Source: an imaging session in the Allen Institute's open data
# Moving against the background: broad suppression and a few conflict cells in mouse visual cortex

A small patch of dots moving against a moving background leaps out at a human viewer. One might expect the cortical cells that see the patch to fire hardest at that moment. In this mouse's primary visual cortex, most did not. Cells that responded well to a lone patch lost about two thirds of their response when a background appeared, and on average it mattered little whether the background moved with the patch or against it.

Scattered among them was a rare kind of cell with the reverse behaviour. Some 43 of 2,803 neurons responded far better when the patch moved one particular way and the background moved against it than to the lone patch or to uniform motion. Their signal came late, reaching half strength about a quarter of a second after the dots appeared. The circuit also changed with depth. Patch-driven cells near the top of layer 2/3 were almost silenced by a background, while cells some 150 µm deeper mostly reported the direction of the whole field.

## The circuit and the experiment

Each neuron in primary visual cortex (V1) is driven from a small part of the scene, its receptive field. Stimuli around that region usually weaken the response, an effect called surround suppression. For motion, the surround poses a real problem. An animal's own movements sweep the whole image across the retina, and a moving object shows up as a local exception to that flow.

The recording comes from one seven-month-old female mouse, head-fixed on a disc and watching a screen with no task. The calcium indicator jGCaMP8s was expressed broadly in neurons and confined to their cell bodies, so excitatory and inhibitory cells are mixed and cannot be told apart. Eight planes, each 400 µm square, were imaged about 11 times a second at depths of 41 to 302 µm. They run from layer 1 through layer 2/3 to roughly the top of layer 4. Responses are given as percentage changes in fluorescence (ΔF/F).

The mouse first saw small gratings that mapped receptive fields, then drifting gratings, then two minutes each of grey and black screen. For the next 51 minutes it saw bright dots on black, in one-second trials separated by half a second of black. The dots formed a central patch an estimated 20° across, a uniform field, or a patch on a background moving differently. Patches and fields took eight directions, backgrounds four. All, 60% or none of the dots moved together, a property called coherence. Each of 92 displays appeared 22 times. Response sizes are for full coherence unless stated.

Well-mapped receptive fields were about 20° wide and lay a median of 19° from the screen centre. Most cells therefore looked at the edge of the patch or just beside it. Running, pupil size and eye position were not available.

## A background suppresses the cells that see the patch

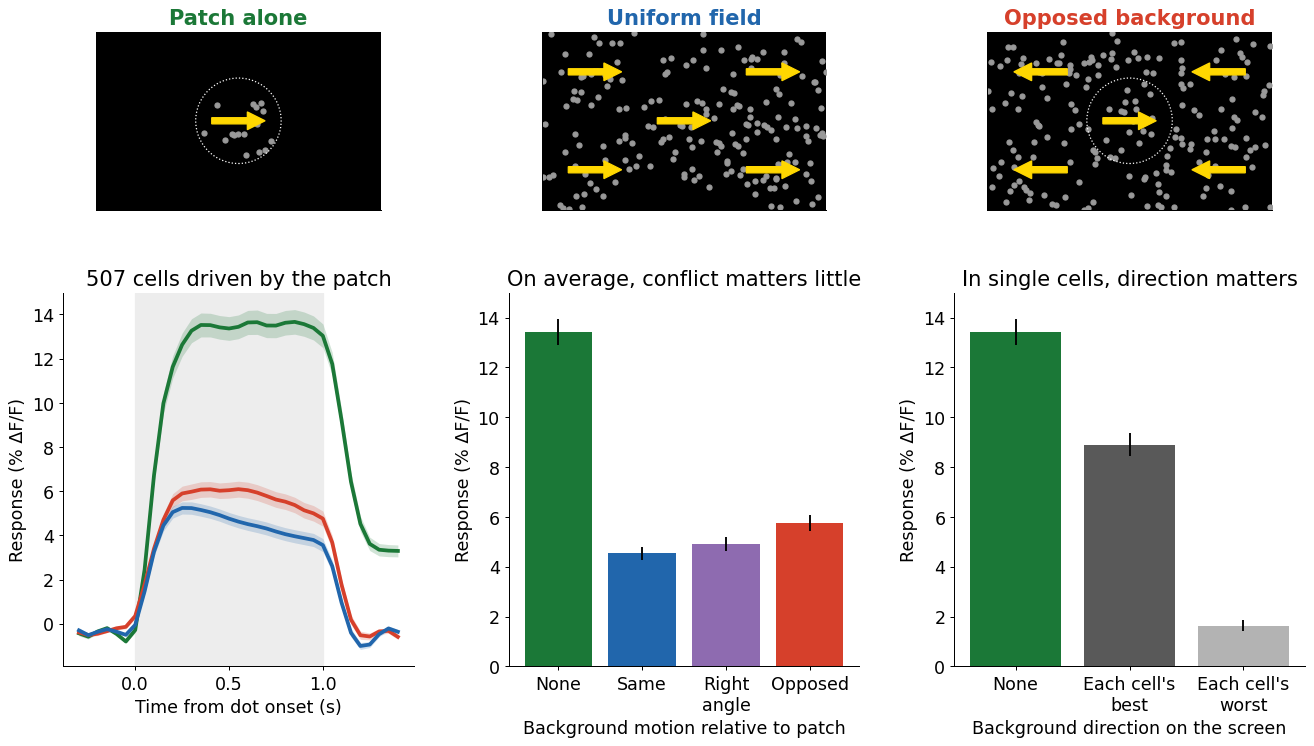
The lone patch strongly drove 507 cells, 18% of the population. Their mean response was about 13.5% ΔF/F, measured on trials other than those that identified them. It fell to about 4.3% when the dots filled the screen and all moved together. With the background at right angles to the patch it was about 4.8%, and with an opposed background 5.5%. Opposition thus restored only about one seventh of what had been lost, and nothing detectable at 60% coherence. The displays in the figure are not drawn to scale.

The suppression did not need coherent motion at all. When every dot moved at random, filling the screen cut the response from 11.7% to 4.6%. It was also fast. The patch response reached half its plateau at 95 ms and the suppression at 110 ms. Poor aim of the patch does not explain the weak release. The 70 patch-driven cells with receptive fields within 12° of the centre fell from 21.5% to 4.7% in a uniform field and recovered only to 5.4% against an opposed one.

Single cells were far from blind to the background's direction, which affected 78% of them. Each cell's best background left a response of 8.9% on average and its worst only 1.6%, both measured on separate trials. In 64 direction-tuned cells shown their preferred patch direction, a matching background left more than an opposed one, 13.8% against 8.9%. Many receptive fields probably reached past the patch, so that the background excited them as well as suppressing them.

Other work shows that somatostatin interneurons pool activity from surrounding cortex and contribute to surround suppression (Adesnik and colleagues, 2012). A pool drawn from cells of all preferred directions would respond to any background. But the background also brightened the screen, and some suppression may be a response to light, inherited from the retina or thalamus. Consistent with that, patch-driven cells that favoured a grey screen over a black one were less suppressed, keeping 58% of their response.

The mouse's superior colliculus behaves differently. There, many superficial excitatory neurons are suppressed by a matching surround and potentiated by an opposed one (Barchini and colleagues, 2018). The typical patch-driven cell in this cortex did nothing so strong.

## A few cells need the conflict

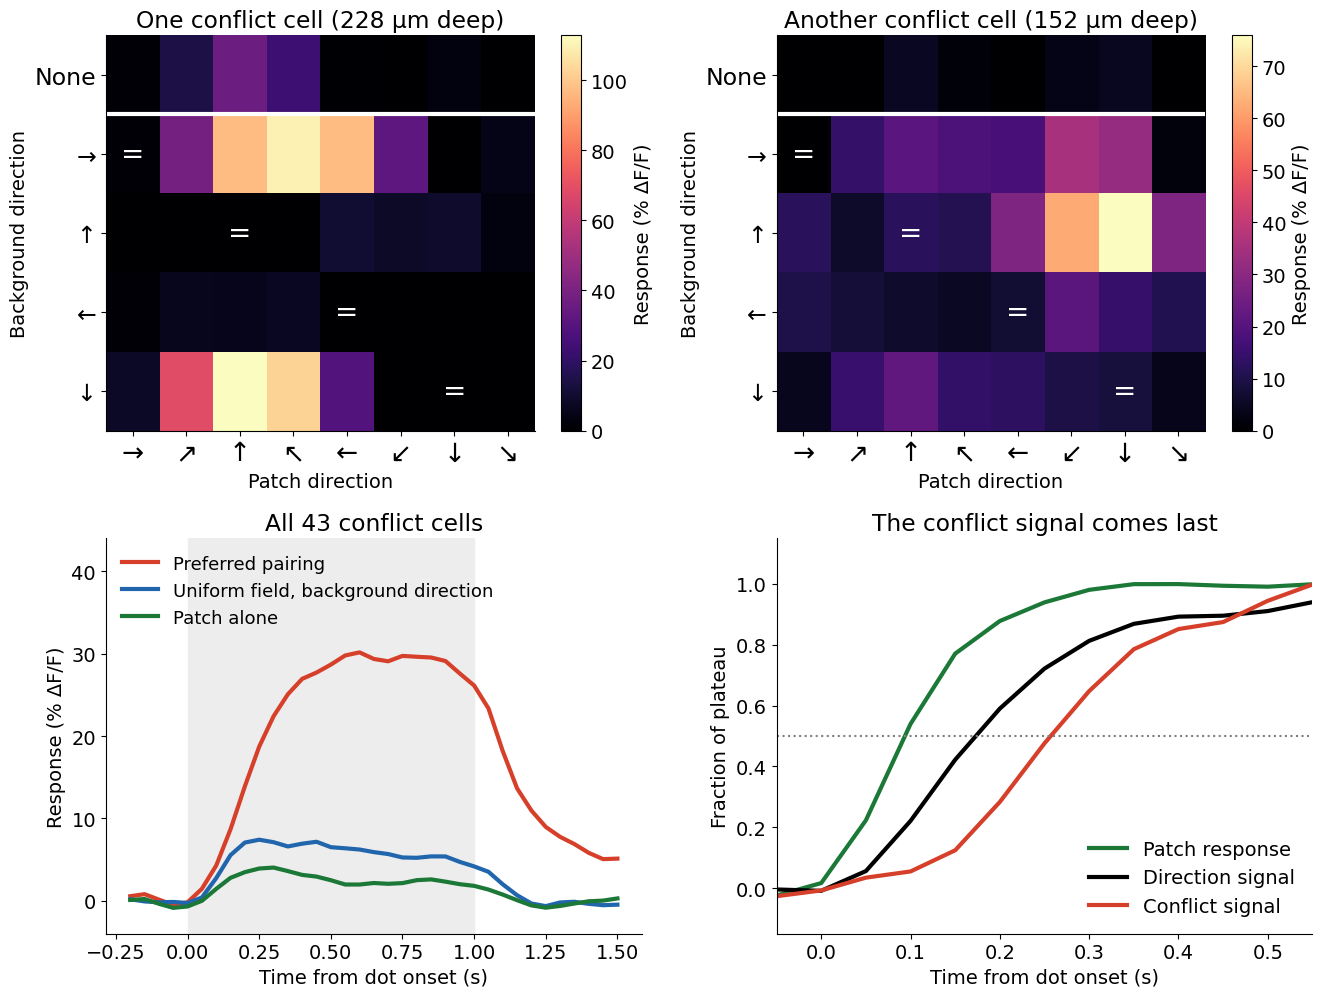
The 43 conflict cells, 1.5% of the population, each responded more to one pairing of patch and background than to the lone patch or to a uniform field moving in either of the two directions. Each did so in both halves of the trials. Shuffled trials produced about four such cells and never more than 11. The criterion is strict, so there are probably more.

Their preferred pairing evoked about 29% ΔF/F on average. The same patch alone evoked 3%, and a uniform field moving in the background's direction evoked 7%. The pairing thus gave nearly three times the other two combined. Picking the best cells flatters that ratio, but cells picked on half the trials still gave about twice the sum on the other half.

In 37 of the 43, the two preferred directions were 135° or 180° apart, although such pairings made up only 43% of those shown. The cells wanted particular conflicts, and about half favoured a leftward or up-and-left patch on a rightward or downward background. The upper right cell in the figure instead responded to a patch moving down on a background moving up, and much less to the reverse (equals signs mark uniform fields). Across the group, reversing both motions cut the response to 6%.

The conflict cells were concentrated where the patch was represented: 34 lay in the half of the imaged cortex that mapped nearest to it. Their preference was weaker but still present on separate trials at 60% coherence. It was present in their raw fluorescence and much smaller in the surrounding tissue. It was unchanged between early and late trials, and between periods of high and low overall activity, a rough stand-in for arousal.

Their extra response to conflict reached half its plateau at about 245 ms (95% interval, 210 to 280 ms). The direction signal of ordinary tuned cells did so at 165 ms, and the plain patch response at 95 ms. Calcium signals blur timing, so the order is more trustworthy than the exact values.

A conflict cell might receive two direction-tuned inputs from neighbouring parts of the scene and fire only when both are active. Or the background might drive it while matching motion in the patch suppresses it, so that conflict releases it. The 12 with well-mapped receptive fields mostly looked beside the patch, a median of 19° from the centre. A background with an empty hole, which would separate these ideas, was never shown. The delay would fit an extra stage of local processing, or feedback from higher visual areas. Such a cell might signal a motion border rather than an object.

## Shallow cells are suppressed, deeper cells follow the field

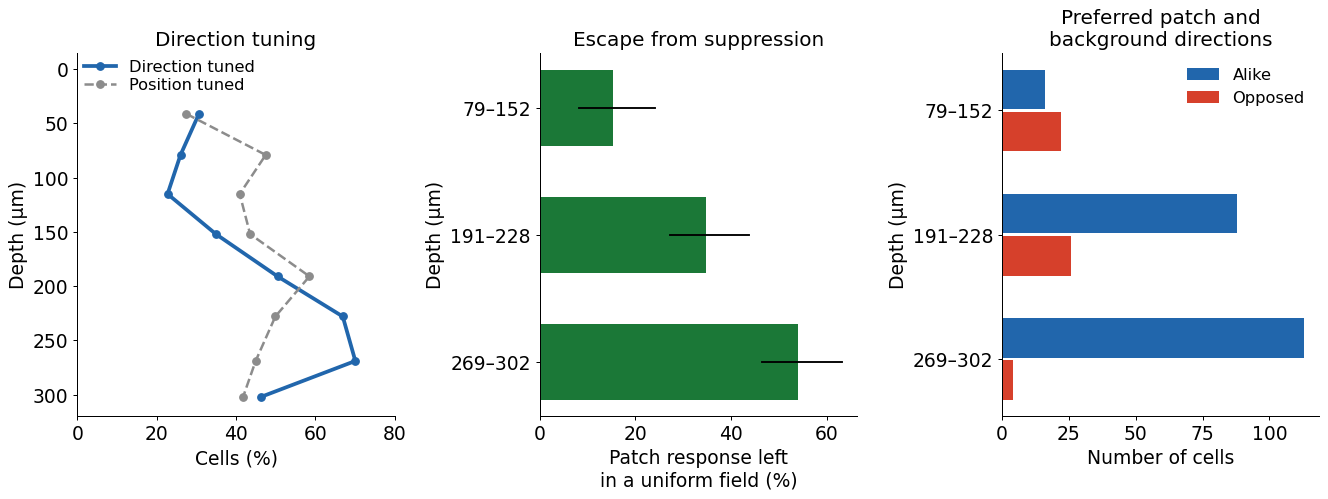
Pooling 60% and full coherence, 47% of cells were tuned to the direction of a uniform field, where chance would give 1%. That average hides a threefold gradient. The fraction was 23% at 115 µm, 50% at 191 µm and 70% at 269 µm. It fell back to 46% in the deepest plane, where cell bodies stood out less clearly. Sixty cells at 228 µm identified which of eight directions had been shown on 79% of trials. Sixty cells at 115 µm managed 34%.

Shallow cells were not merely harder to record. They were nearly as often tuned to stimulus position, 41% at 115 µm against 45% at 269 µm. The gradient remained among cells of similar signal quality, and after discounting fluorescence from the surrounding tissue (17% against 67%).

Suppression ran the other way. In a uniform field, patch-driven cells at 79 to 152 µm kept only 15% of their patch response. Those at 191 to 228 µm kept 35%, and those at 269 to 302 µm kept 54%. The same trend held among cells with receptive fields near the patch. With their best background, the deepest group lost almost nothing, while the shallowest still lost about 70%.

The way cells combined the two motions changed too. In 302 cells, both the patch direction and the background direction affected the response. In 218 the two preferred directions were alike, within 60°, as expected if one receptive field straddles the border. In 52 they were opposed, more than 120° apart. Opposed cells were about as common as alike cells in the shallow planes, 22 to 16, but were outnumbered 113 to 4 in the deepest two.

This suggests that deeper cells measure motion and shallower cells compare it with its context. Two results limit that reading. The 43 strict conflict cells were spread across depths, with no clear shallow bias. And tuning to the lone patch also rose with depth, from 7% to 33% of cells, so suppression cannot be the only reason that shallow cells were poorly tuned.

O'Herron and colleagues (2020) found that responsiveness to full-screen gratings nearly doubles from upper layer 2/3 to layer 4, and raised stronger superficial suppression as one possible cause. This session shows such a suppression gradient, with dots.

## Coherence changes which cells are active, not the total

The population's mean response to a full screen of dots was 3.4% ΔF/F for random motion, 3.6% at 60% coherence and 3.5% at full coherence. Individual cells changed a great deal under that flat total. Direction-tuned cells responded to random motion with 5.7%. Full coherence raised this to 15.9% in their preferred direction and lowered it to 0.5% in the opposite one. The gains of some cells were paid for by the losses of others. That would follow if each cell summed the dots moving its way, perhaps with shared inhibition holding the total steady.

Tuning for dots was broad. Among 614 cells tuned to both dots and gratings, dots moving 45° off the best direction still evoked about two thirds of the peak response. Gratings 45° off evoked no increase. Two thirds of these cells preferred the same direction for both, to within 45°. The likely reason for the difference is that a grating contains one orientation, whereas dots contain all of them and can excite a cell over many directions. Neighbouring cells were no more alike in preferred direction than distant ones.

## The background is easy to read and the patch is hard

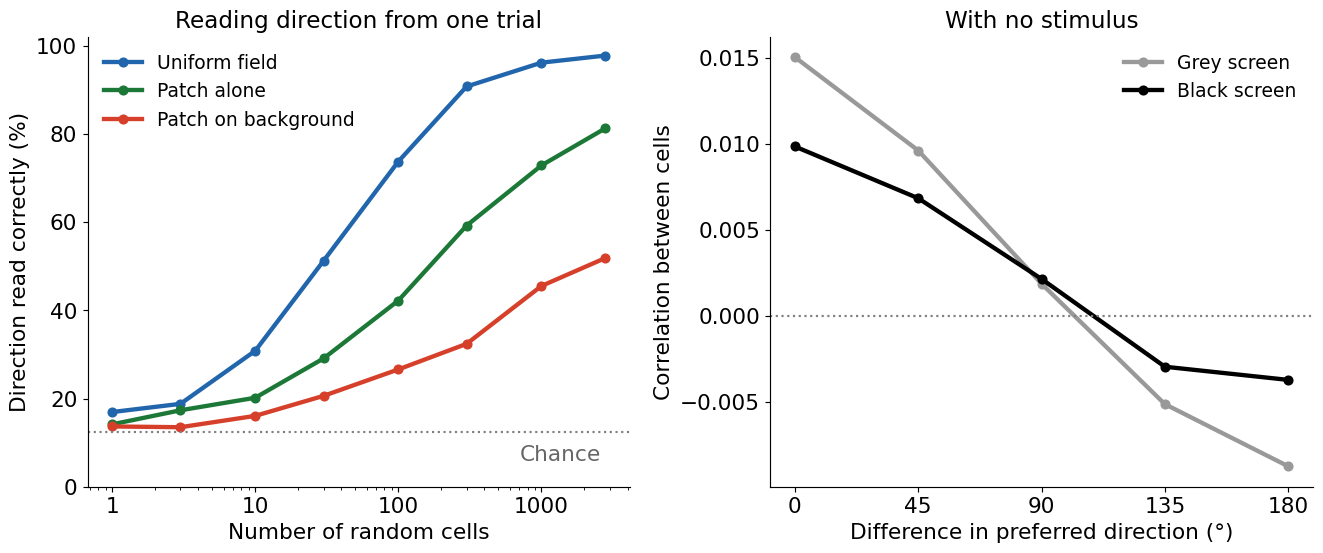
On a single trial, 100 random cells identified the direction of a uniform field 74% of the time, where chance is 12.5%. Three hundred reached 91% and the whole population 98%. The ten most informative cells alone reached 87%.

The patch took far more cells. One hundred random cells gave 42% for a lone patch and 27% for a patch on a background. The whole population gave 81% and 52%. Some of this difficulty is geometry, since most receptive fields lay partly or wholly outside the patch. Even so, the background took over the signal that had carried the patch. A readout that had learned lone patches, when given opposed displays, pointed near the background's direction on 66% of trials and near the patch's on 20%.

The dominant signal blended the two motions. If cells subtracted the background's flow, a background at right angles would push the reported patch direction 45° away from it. Instead it pulled the report about 55° towards itself, and about 45° even among cells with receptive fields within 12° of the centre. A weaker signal for relative motion could still lie beneath this blend.

The population did register that a conflict was present. Mean activity showed this poorly, rising from 3.8% to 4.2% ΔF/F, a difference within the noise. The pattern across cells showed it well. A pattern learned on three background directions separated large conflicts from small or absent ones on the fourth with a score of 0.84, where 0.5 is chance and 1 is perfect. It worked for three backgrounds (0.91 to 0.98) and largely failed for one (0.57). Without the 43 conflict cells the score was still 0.83, so they are probably the visible extreme of a weaker, widespread sensitivity.

## Other cells fire in the gaps

In 193 cells, 7% of the population, activity was lower during screen-filling dots than in the gaps. During the dots their mean estimated firing was about half its level on a steady black screen, although only about six in ten fell below that level. In the gap it rose nearly fivefold, and 166 of them showed a clear response after the dots vanished. Some may be rebounding from inhibition, and others simply responding to darkening.

The end of the lone patch had its own following. A group of 138 cells was active by about 0.3 s after it disappeared and was still climbing when the next trial began. Only four of them were among the 507 patch-driven cells. The 28 with well-mapped receptive fields looked beside the patch, a median of 26° from the centre. A reasonable guess is that the active patch inhibits a ring of neighbouring cortex, which rebounds when released. A slow response to the loss of light is also possible.

## With no stimulus, the same groupings persist

Grey and black screens were different conditions for this cortex, although mean estimated firing differed by only 7%. The switch to black turned on 43 cells, none of them conflict cells, and turned off 81. The dark-preferring cells rose by 31% ΔF/F in the first half minute and were still 15% up in the last. Across all cells, preferring black went modestly with preferring the lone patch to the full field (rank correlation 0.27). Slow drifts can be as large: about 90 cells fell as far between the first and second minutes of black. But both groups changed within seconds of the single switch, which points to the light.

Direction preferences also showed in the fluctuations on blank screens, as the right panel of the last figure shows. Among 500 strongly tuned cells, with population-wide fluctuations set aside, pairs preferring the same direction had a mean correlation of +0.015 on grey. Pairs preferring opposite directions had −0.009. On black the values were +0.010 and −0.004. These are tiny for any one pair, but the differences are more than ten times the spread obtained by shuffling preferences. They hold for cells more than 40 µm apart, so shared light between neighbours is an unlikely cause.

Both blank periods came before the first dot trial, so the day's exposure to dots did not create this structure. Cells with similar responses are known to be preferentially connected in mouse visual cortex (Ding and colleagues, 2025). Such wiring, or shared input, is the probable source.

## What this session suggests

In this one animal, a fast suppression, needing no coherent motion and strongest near the surface, removed most of upper V1's response to a small patch. What remained largely followed the background's direction. A slower, selective signal marked particular combinations of opposed motion, most clearly in a few dozen cells.

Full-field motion can move a mouse's eyes, and this could contribute to the late signal. Whether the conflict cells are excitatory or inhibitory, and whether the mouse uses them to find moving objects, remain open.

